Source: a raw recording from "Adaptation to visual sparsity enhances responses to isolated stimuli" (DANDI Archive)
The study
The authors image genetically targeted neurons of the motion-vision pathways in the optic lobe of living, head-fixed Drosophila by two-photon microscopy while the fly views light and dark patterns. They ask whether and how responses depend on stimulus sparsity, that is, whether contrast changes are rare and isolated or dense.

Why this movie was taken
It is one of many recordings across cell types and flies, not chosen for what it shows. Tm3 neurons (medulla cells of the ON, or brightening, pathway) express GCaMP6f (UAS-GC6f/+; Tm3/+), brighter when calcium rises. Female, 2-7 days old; one optical plane, 930 nm excitation. Top: fluorescence. Bottom: difference from each pixel's median in this clip (grey none, white brighter, black dimmer). First minute (0-59.69 s) of a 15 min recording; 195 frames, each averaging 4 raw frames, about 0.31 s apart at the stated 13 frames/s (the file also carries a conflicting rate of 3). Background subtracted, smoothed (more in the bottom panel), fixed contrast. Stimulus identity and times, spatial scale and orientation are not recorded. Speckle is photon noise; paired black and white edges may be tissue motion; faint stripes may be stray stimulus light. No bleaching correction.

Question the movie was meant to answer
Does calcium in Tm3 neurons change during visual stimulation, and if so when, where in the field, and in which direction?

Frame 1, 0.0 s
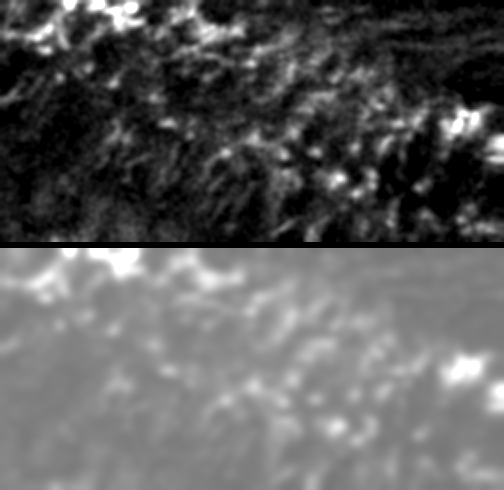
Tm3 neurons carry brightening signals inward through the fly's optic lobe. From other work, their dendrites in the outer medulla receive input from the lamina cell L1; light hyperpolarises L1, reducing its inhibitory glutamate release, so Tm3 depolarises. That route needs the chloride channel GluClα but is not a single synapse, because GABAergic inhibition contributes and Tm3 keeps its response when only its own GluClα is lost (PMC6845231). Calcium then enters, and Tm3 terminals release acetylcholine in the inner medulla, partly onto the motion detectors T4 (PMC5435463), and in the lobula. Each Tm3 views a small patch of the eye, so a stimulus is mapped across neighbouring columns. GCaMP6f reports the calcium step, and the experiment asks how it depends on whether contrast changes are isolated or dense.

At the start, the labelled arbor appears as fine oblique neurites and scattered bouton-like swellings, with much stronger clusters at two edges of the tissue; these could be terminals, dense branches or cell bodies, since the layer is not identified. Nearly all these structures are above their own median for the minute, and none is clearly below. Because the difference follows the anatomy so closely, calcium is probably raised across many Tm3 cells at once, perhaps by light or laser onset. Bleaching, or the plane later shifting off these neurites, could also make the first frame look high, so only its later time course can separate them.

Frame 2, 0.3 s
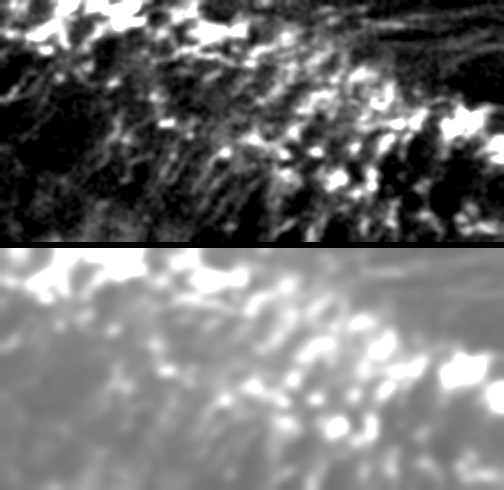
Calcium is rising quickly in many Tm3 neurites at once. Within one 0.3 s step, the bouton-like swellings and the strong clusters at both tissue edges brighten sharply without moving, and new bright segments stand out among the branches near the second cluster. This weakens bleaching and plane shift as explanations for the high start: bleaching only dims, and the outlines stay in register.

The rise is uneven. The thin oblique neurites and several small swellings on the opposite, dimmer side barely change, which argues against a simple gain or laser step. Tm3 cells serving part of the visual field were probably depolarised by a brightening there, through relief of L1's glutamatergic inhibition, with calcium entering most strongly at swellings rich in calcium channels. Laser onset seen by the eye could do the same. The dimmer side may view another region, or hold thin processes with little calcium entry.

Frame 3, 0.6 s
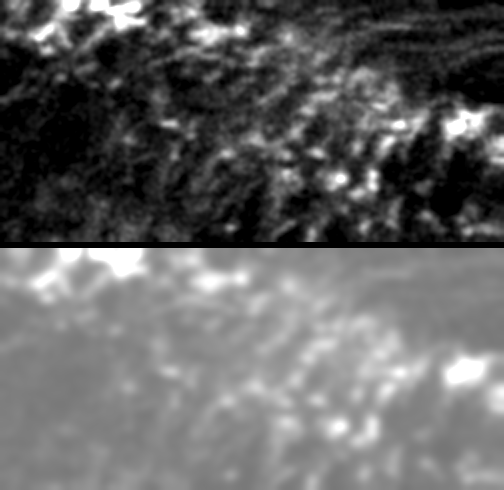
Calcium is already falling in the Tm3 neurites, so the rise was a brief transient rather than a step to a held level. Within 0.3 s the branches and most bouton-like swellings dim sharply while their outlines stay in place, though many remain above their own median. Tm3 drive has probably ended or weakened, leaving pumps and buffers to clear calcium. GCaMP6f itself takes a few tenths of a second to decay, so the underlying signal may have ended earlier.

The strongest edge clusters and a few large swellings stay brightest, perhaps because they took in more calcium or clear it more slowly; display saturation hides part of their fall. The thin oblique neurites fade too, so they probably share the response weakly, and the earlier contrast with them was overstated. A brief focus shift could dim many structures together, but the preserved outlines make it less likely. Without stimulus times, a flash and an adapting response to maintained light remain indistinguishable.

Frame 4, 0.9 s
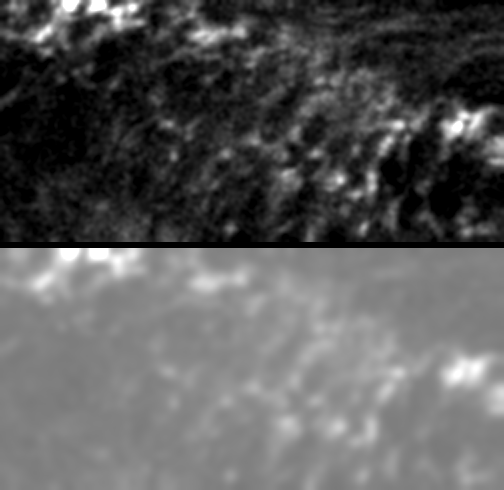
Tm3 calcium keeps falling, with no sign of renewed drive, as expected if entry has largely stopped and pumps and buffers are clearing what remains. The swellings and branches lose much of their excess while keeping their positions and outlines. Neurites on the dimmer side are now close to their median for the minute. None is clearly below it, so the fall looks like recovery so far, with no sign yet of active suppression by darkening.

The clusters at the two tissue edges and the larger swellings remain raised. The cluster beside the dark gaps now drops out of saturation in places, showing that it shares the decline. Its lasting signal may therefore come mainly from a larger starting rise or more indicator, so slower clearance is not required. A decline over several tenths of a second also fits GCaMP6f's own decay, so the Tm3 voltage response may have ended well before this point. Some bleaching could add to the dimming, but it cannot explain the earlier rise.

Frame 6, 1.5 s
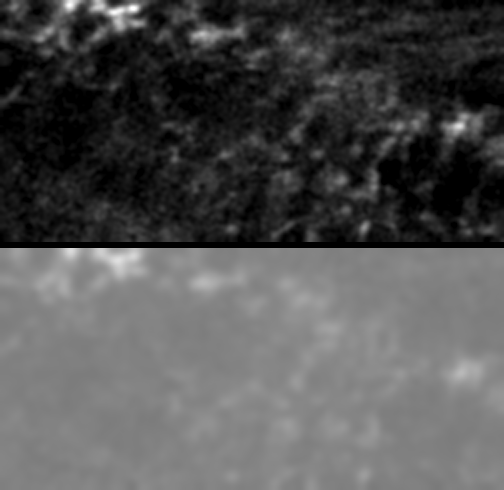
Tm3 calcium returns most of the way to its median for the minute, and no second rise interrupts the fall, so little new calcium is probably entering most of these processes. The decline is not synchronous. Of two neighbouring swellings near the dark gaps, one dims mainly by 1.2 s and the other mostly afterwards, while the cluster beside the gaps loses much of its excess across both steps. Swellings toward the opposite edge keep more of theirs, and the strong edge cluster is still clearly raised.

Single Tm3 processes may therefore differ in calcium load, clearance or remaining input. A tail lasting more than a second after the peak is long for GCaMP6f unbinding alone, so lingering calcium or weak continued drive probably contributes, at least in the edge cluster. Fine curved neurites become visible near the gaps as the cluster's pattern changes, so a slight plane shift may account for some local differences. Nothing clearly falls below its median, so there is still no evidence of suppression.

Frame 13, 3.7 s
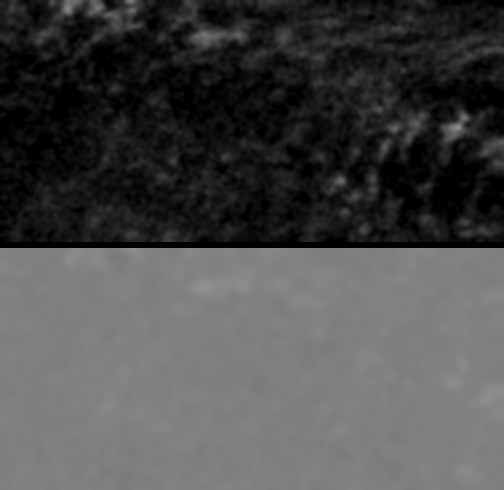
Tm3 calcium largely returns to the clip median, so the early response was a transient lasting about two to three seconds. The small swellings and branches in the middle fade into the background mostly by 2.5 s. The strong edge cluster does not fall as one: its outer parts decline steadily, whereas its inner core stays about 200% above median from 1.2 to 1.8 s, then halves by 2.2 s. That local plateau and drop fit weak continued input to some processes better than slow clearance alone, though a small plane shift could sharpen the drop.

The elongated cluster next to it brightens again by 2.5 s, to about 125% above median, and fades over the following second. A smaller, separate rise follows beside the dark gaps at 2.8 s, in the outer rod-like process and the swellings below it. These may be local calcium entries in one or a few Tm3 cells each, but the elongated cluster's outline also changes, so movement remains possible there.

Both edge clusters and the long thin neurites stay visible at or near their median, reflecting resting calcium and indicator content. Nothing goes clearly below it, so there is recovery without evident suppression.

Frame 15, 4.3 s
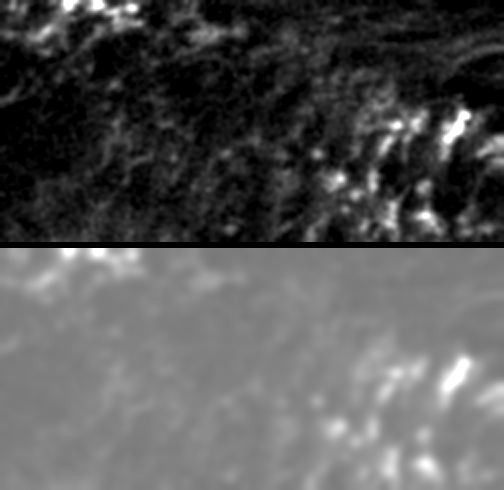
A second calcium rise begins in Tm3 neurites, so the population can be driven again within about four seconds of the first peak. One rod-like process and a few swellings beside the dark gaps edge up at 4.0 s. By 4.3 s most swellings there and the strong edge cluster are well above their median. The gap group may lead slightly, but one averaged frame cannot separate staggered input from a stronger, more easily detected response.

Recurrence makes laser onset an inadequate explanation for both rises, and renewed visual brightening is the likely drive, although stimulus times are missing. The response is again uneven: the middle rises weakly, while the thin oblique neurites barely change. The elongated cluster that brightened alone at 2.5 s also changes little, so its calcium may follow different input. Some processes sharpen at 4.0 s, so a small focus shift may contribute, but it would not readily brighten separate groups this strongly.

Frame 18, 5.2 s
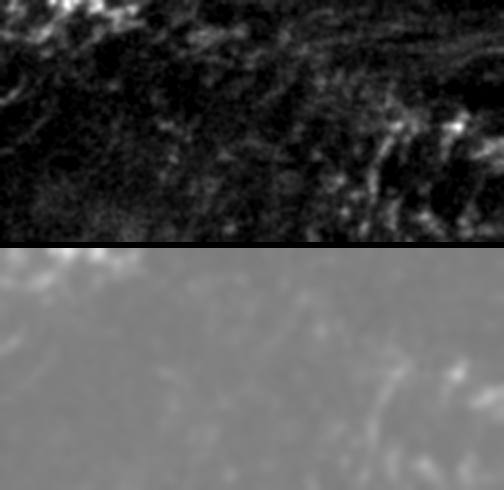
Calcium entry in the second Tm3 response is mostly over, and the gap-side processes recover within about a second. Their swellings are highest at 4.3 s, ease slightly by 4.6 s, then lose most of their excess by 5.2 s, consistent with a brief drive followed by extrusion and GCaMP6f decay. The strong edge cluster holds its excess longer, dropping clearly only at the end, much as it lagged after the first response. That repetition makes longer-lasting input or slower clearance there more likely, though display saturation may hide an earlier fall.

Fine processes between the two groups become slightly more raised at 4.6 s, while the gap swellings are already falling. Input may reach neighbouring columns at different times, but the effect is faint and lasts one frame. The process bordering the gaps changes from a beaded to a more continuous outline as its swellings dim, and thin neurites sharpen at the opposite side, so a small plane shift probably contributes. No process falls clearly below its median, so suppression remains undetected.

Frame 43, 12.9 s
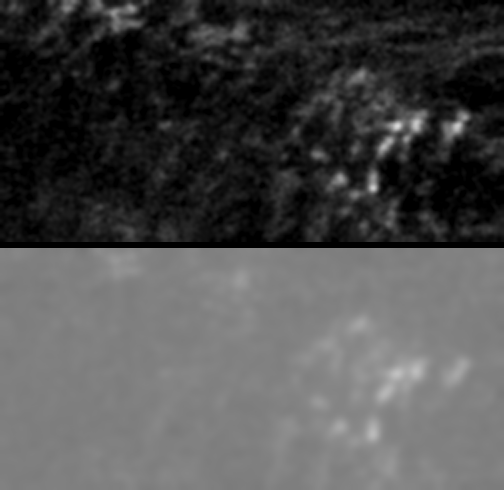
The Tm3 population is being driven repeatedly, and its groups answer in sequence. The edge cluster recovers by about 6.8 s, later than the gap side. At 7.4 s both edge clusters and the inward processes near them rise (edge cluster about 180% above median) while the gap-side processes stay at theirs. By 7.7 s the rods, gap branch and fine processes between the groups have joined, and at 8.0 s the outer rod peaks while both edge clusters are already falling. The arbor keeps its position across these frames, so calcium entry arriving later at the gap side explains this better than movement. A brightening that crosses neighbouring columns from the edge side toward the gaps would fit, although different response delays in the two groups would give the same order.

Weaker, staggered activity follows. A thin branched process in the middle is faintly raised at 10.2 s, the elongated cluster repeatedly from 10.5 to 12.0 s, the strong edge cluster modestly from 11.1 to 12.3 s, and the gap branch and inner rod at 11.4-11.7 s. At 12.9 s the gap side rises strongly instead (branch about 165%, inner rod about 140%), with the set-back branch, while both edge clusters barely exceed their median. Here the gap group responds without an edge response before it in the same burst, so a fixed edge-to-gap delay cannot explain this onset. Local brightening reaching different columns probably does, though state or adaptation could contribute. Faint dips beside the gaps near 7 s are too weak to call suppression.

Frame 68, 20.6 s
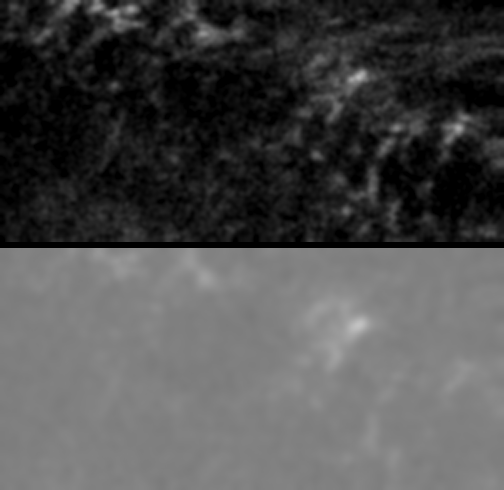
Activity in the Tm3 population spreads from the gap side to the edge side, the opposite of the order near 7.4 s. As the gap branch and inner rod fall at 13.2 s, the elongated cluster and the inward processes near it peak at about 140-150% above median, and the strong edge cluster follows at 13.5-13.8 s. Both orders in the same processes mean that a fixed delay between groups cannot explain the sequence; brightening that reached these columns in the reverse order would. A sideways shift at 13.5 s makes paired edges beside the gaps but does not affect the earlier onsets. By 15.4 s every group is near its median.

The set-back branch then responds almost alone. It rises from 16.0 s, holds about 140-150% above median from 16.6 to 17.5 s, and steps to about 220% at 17.8 s as the strong edge cluster rises modestly. It loses most of this by 18.8 s, and the inner rod brightens briefly on its own. Nearly two seconds of unbroken elevation suggests prolonged or repeated drive to a few cells, since the gap swellings keep their outlines and stay near median.

A further sequence starts at 20.0 s in the strong edge cluster, reaches the elongated cluster and the processes beside it at 20.3 s, and peaks in the set-back branch at 20.6 s as the outer rod begins to rise. That is the edge-to-gap order again. Dips beside the gaps remain too faint to show suppression.

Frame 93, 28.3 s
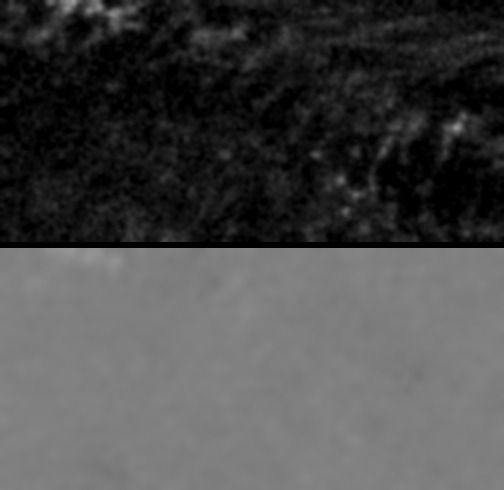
The Tm3 sequence that began at the edge side ends beside the gaps: the outer rod and the processes at the tissue margin peak at 20.9 s, about 100% above median, when both edge clusters are already near theirs. Activity then stays local and keeps changing place. The set-back branch falls to about 60% above median by 21.2-21.8 s but lingers near 50% until 23.1 s and reaches its median only at 24.0 s, with a brief recovery at 22.5 s. This tail is longer than the branch's own earlier fall at 18.5 s, so weak continued drive is likely. The inner rod rises briefly at 21.8 s while the branch falls.

The elongated cluster and fine processes just inside it respond twice, at 24.3-24.6 s and again from 25.8 s with a peak near 115% at 26.2 s; it is back at its median at 25.2 s, so these are separate responses. The gap branch and swellings near the gap margin are faintly raised at 25.5-25.8 s, though streaks there may include movement or stray light. The strong edge cluster then responds almost alone, staying about 50-70% above median from 27.1 to 28.0 s, when its elongated neighbour is near its median. These neighbours therefore probably receive partly separate input, as columns viewing different places would.

By 28.3 s only the edge cluster remains slightly raised; weak dips beside the gaps, where the process outline also thins, do not establish suppression.

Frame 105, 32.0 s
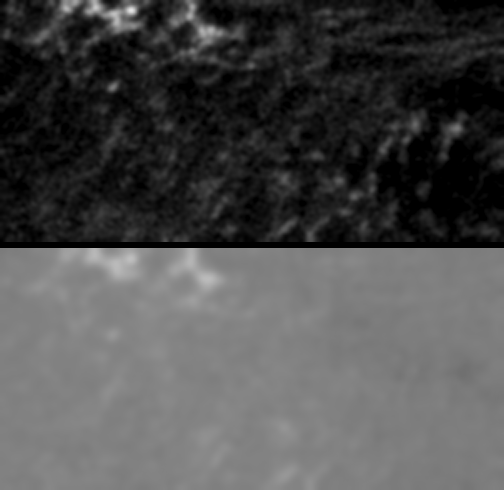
Many Tm3 neurites switch from quiet to active together, as a broad but regionally limited brightening would make them do. The edge cluster loses its remaining excess by 28.9 s, and apart from a very faint rise beside the gaps near 29.5 s, the population stays close to its median until 31.4 s. Within the next 0.6 s, the edge cluster and its elongated neighbour rise strongly, with an isolated swelling, fine neurites in the middle and short oblique processes at the opposite tissue edge rising more weakly. The gap-side swellings stay quiet, which argues against a global light or laser change.

The two edge neighbours, which separated at 27.1 s, now respond together, so they probably share some input as well as having private input. Sharper middle neurites suggest that focus may contribute. The elongated cluster was slightly below its median around 28.9-29.5 s. That could reflect darkening, but the median of an often-active process may exceed its true rest, so suppression remains unproven.

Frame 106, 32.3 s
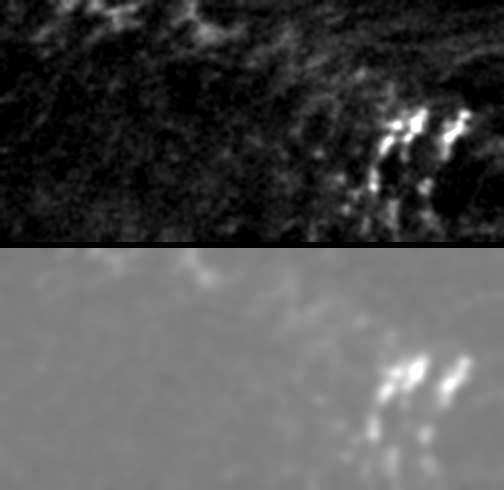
Calcium now surges in the Tm3 processes beside the dark gaps, one frame after the edge clusters. Within 0.3 s, the two rod-like groups go from slightly below their median to about 320% and 240% above it, among the strongest signals since the opening response, and weaker processes farther along the gap margins join them. Their positions hold, so strong new calcium entry explains this better than movement.

Brightening has probably reached these columns slightly after those serving the edge clusters, as near 7.4-7.7 s. Fine processes between the groups rise at the same time, which would fit a moving edge. Because the gap side led at 12.9-13.2 s, a fixed lag of this group cannot account for all these sequences, although brightenings at separate places in turn would look similar. The gap group's quiet at 32.0 s was a delay, and a laser or gain change would not reach the two groups one after the other.

The middle neurites and short oblique processes return almost to median in one frame. That is fast even for GCaMP6f, so a small plane shift probably exaggerates the handover. The faint dip at the gaps just before the surge is too weak to show suppression.

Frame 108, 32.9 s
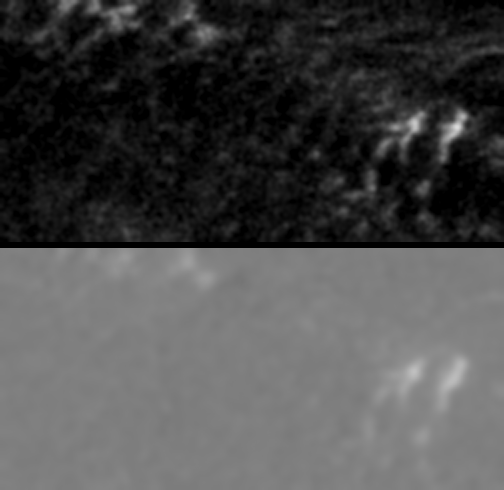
Calcium entry beside the dark gaps has largely ended, and the Tm3 processes there are recovering within about 0.6 s of their surge. They do not fall together: the branch bordering the gaps and the weaker swellings farther along lose much of their excess by 32.6 s, while the two rod-like groups stay near saturation until then and drop clearly by 32.9 s. Longer input to the rods could explain this, but saturation may hide an earlier decline. The smoother outlines and slight displacement at 32.9 s suggest that tissue movement adds to the final dimming.

The edge clusters brighten again at 32.6 s, then weaken, so their drop at 32.3 s was not the end of their response; this weakens my idea of a clean handover. A second brief input is possible, but such rapid alternation in GCaMP6f probably includes focus change. Fine processes between the groups are already fading at 32.6 s, giving no further support for a moving edge. No clear suppression appears.

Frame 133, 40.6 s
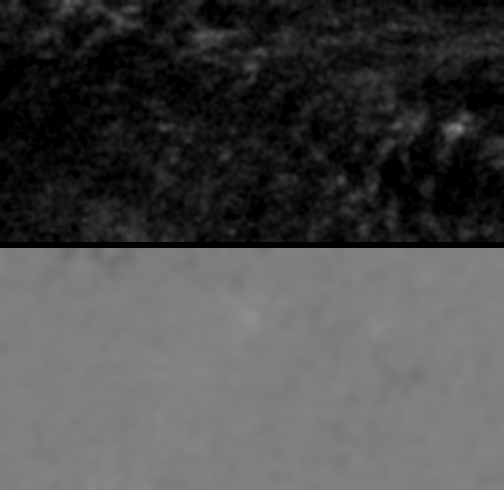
Tm3 neurons produce one strong sequence in these eight seconds, and it runs from the gap side toward the edge side, the reverse of 32.0-32.3 s. The gap processes are back near their median by 34.2 s. At 36.0 s the elongated cluster brightens almost alone, to about 90% above median, and fades by 36.6 s, a local drive that its strong neighbour does not share.

At 37.2 s the outermost gap processes begin to rise. At 37.5 s the inner rod and gap branch reach about 200-225% above median, while the strong edge cluster is still slightly below its own. By 37.8 s the gap side has lost most of this; the strong edge cluster (about 85%), the inward processes near it (about 150%) and short oblique processes at the opposite tissue edge (about 180%) are now at their highest. The order matches 12.9-13.8 s. Since the same groups have fired in both orders, intrinsic delays cannot set the sequence, whereas a brightening that crosses these columns in either direction could. Separate brightenings in turn remain possible. The field is displaced slightly at 37.8 s, which may affect the finest processes but not the large early rise beside the gaps.

The edge cluster is near its median by 38.8 s. Recovery within about a second of its peak makes intrinsically slow clearance there less likely; its earlier tails probably reflected longer input or larger loads. Its weak dip from 39.4 to 40.6 s, when the gap processes also dip slightly, does not establish suppression, because the median was set partly by active periods.

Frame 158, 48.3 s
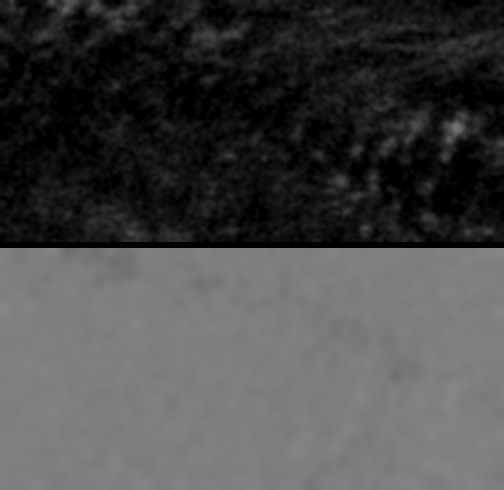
Tm3 neurons remain mostly quiet, with one clear response that again starts on the edge side and ends beside the gaps. After a faint rise in the elongated cluster at 42.2-42.5 s, curved processes beyond the strong edge cluster appear at 44.3 s and persist to 44.6 s, when the edge cluster itself rises to about 50% above median. Its inner core and elongated neighbour barely join. Swellings along the gap margin and the gap branch rise with it and peak at 44.9 s, at about 55-60%, and the outer rod peaks last, at 45.2 s, about 165% above median. It has lost most of this by 45.8 s and is near its median by about 46.8 s. The inner rod rises only weakly.

A brightening that reached a limited set of columns in turn would fit, and the early onset on the edge side makes a simple gain change unlikely. Because some outlines beyond the edge cluster emerge only at this moment, a plane shift may add to the first part of the sequence; it does not readily explain the later, strong outer-rod rise. The elongated cluster brightens faintly again at 46.2-46.5 s, out of step with the rod.

The edge cluster repeatedly sits about 20-30% below its median, joined by its elongated neighbour at 48.3 s. A return to rest below a median raised by earlier activity fits, and slow bleaching or a plane shift may add to it, so it still does not show suppression by darkening.

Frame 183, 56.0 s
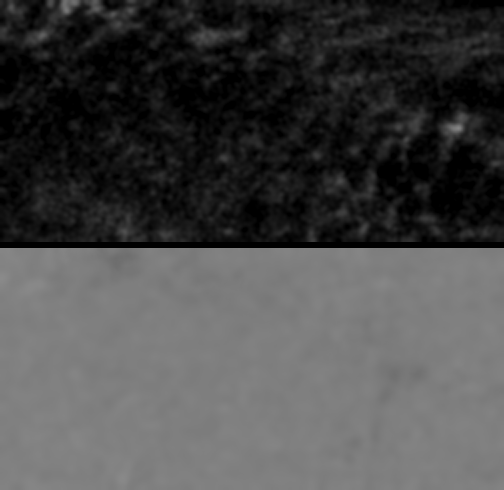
Tm3 neurons stay near rest for most of these eight seconds, with one brief regional response. At 49.8 s the outer rod and the swellings below it begin to rise, and at 50.2 s they peak with the processes at the tissue margin, about 70-120% above median. Short oblique processes at the tissue edge between the gaps and the middle peak at 50.5 s, near 95%, while the outer rod is already falling. The inner rod, gap branch and both edge clusters do not join, so drive to a limited set of columns, perhaps reached slightly in turn, is more likely than a gain change. Most of this is over by 51.4 s. The field shifts only slightly, so focus may sharpen fine neurites but need not supply the main signal. The faint edge-cluster rise at 51.1 s and those in the set-back branch at 53.2 and about 55 s are too small to interpret.

From 51.7 to 56.0 s, a weak dip persists along the gap-side processes, most clearly the inner rod, which often sits about 35% below its median. It follows their oblique shape, which makes sideways movement less likely. It is a lasting low level and not a brief fall tied to a response. Long thin neurites elsewhere that never respond lose only about 5% over the same minute, so bleaching alone is unlikely to explain it; a median raised by the active first half-minute or a focus change could. Suppression by darkening remains unproven.

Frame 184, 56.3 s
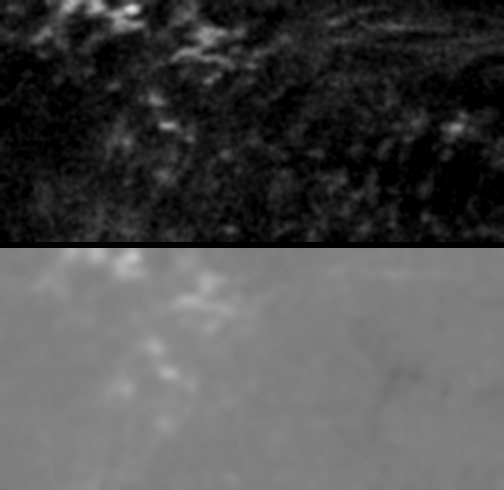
Many Tm3 processes on the edge-cluster side switch from near rest to active within 0.3 s, the broadest rise on that side for many seconds. The strong edge cluster and its elongated neighbour brighten together to about 70-90% above median, and a scattered set of swellings running inward from them rises out of the background, to about 210% overall. The gap-side processes do not join, so a global light or laser change is unlikely. A brightening covering the columns on one side would fit. At 32.0 s the gap group lagged by one frame, so its quiet here may be only a delay.

A curved process alongside the elongated cluster appears and the thin oblique neurites sharpen. The same curved process accompanied earlier responses of that cluster, and the long unresponsive neurites hardly move, so calcium entry is likely to supply most of this, with a small plane shift as a possible addition.

The gap-side dip looks slightly deeper for this one frame, but by little more than the usual scatter between frames. A broad rise elsewhere also increases the background subtracted from the whole field, so this still does not show suppression.

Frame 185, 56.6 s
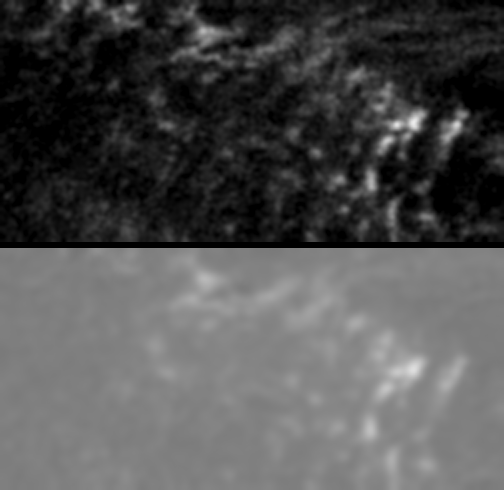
Calcium now surges in the Tm3 processes beside the dark gaps, one frame after the edge-cluster side, so their quiet at 56.3 s was a delay. The inner rod goes from below its median to about 190% above it within 0.3 s, joined by the gap branch, the outer rod and the swellings farther along the gap margin. The same order occurred at 7.4-7.7 s and 32.0-32.3 s, and the opposite order at 12.9-13.8 s and 37.5-37.8 s. Processes that fire in both orders are probably being driven in turn from outside, and fixed response delays cannot account for it.

This time, a chain of fine processes linking the elongated cluster to the gaps also rises, while the strong edge cluster falls nearly to median. The inward swellings lose about half of their excess and the elongated cluster stays raised. Brightening sweeping across neighbouring columns would fit, with its direction differing between events, although separate brightenings in turn remain possible. The edge cluster's loss is fast for GCaMP6f, and the field is displaced slightly at this moment, so movement probably exaggerates the handover. The inner rod's dip ends in strong excitation, without showing suppression.

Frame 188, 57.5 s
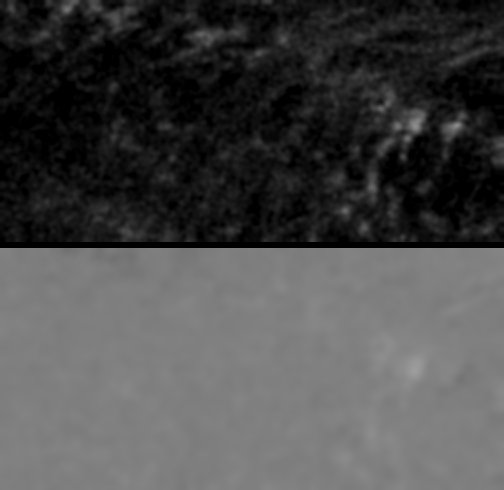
Calcium entry beside the dark gaps is no longer outpacing clearance, and the Tm3 response ends within about 0.9 s of its surge. The two rods hold near their peak through 56.9 s, while the elongated cluster and much of the chain linking it to the gaps are already fading; the part of the chain nearer the gaps keeps its excess slightly longer. Recovery thus broadly follows the order of the rises, as expected if brightening passed across neighbouring columns, although larger calcium loads at the gaps would also outlast weaker ones.

The rods then separate: the outer one returns almost to median by 57.2 s, whereas the inner one stays clearly raised and keeps a small excess at 57.5 s. Longer input or a larger load there is likely, but the outer rod's softened outline and faint dark edge suggest that movement hastens its apparent fall. The strong edge cluster ends marginally below its median, too weakly to show suppression.

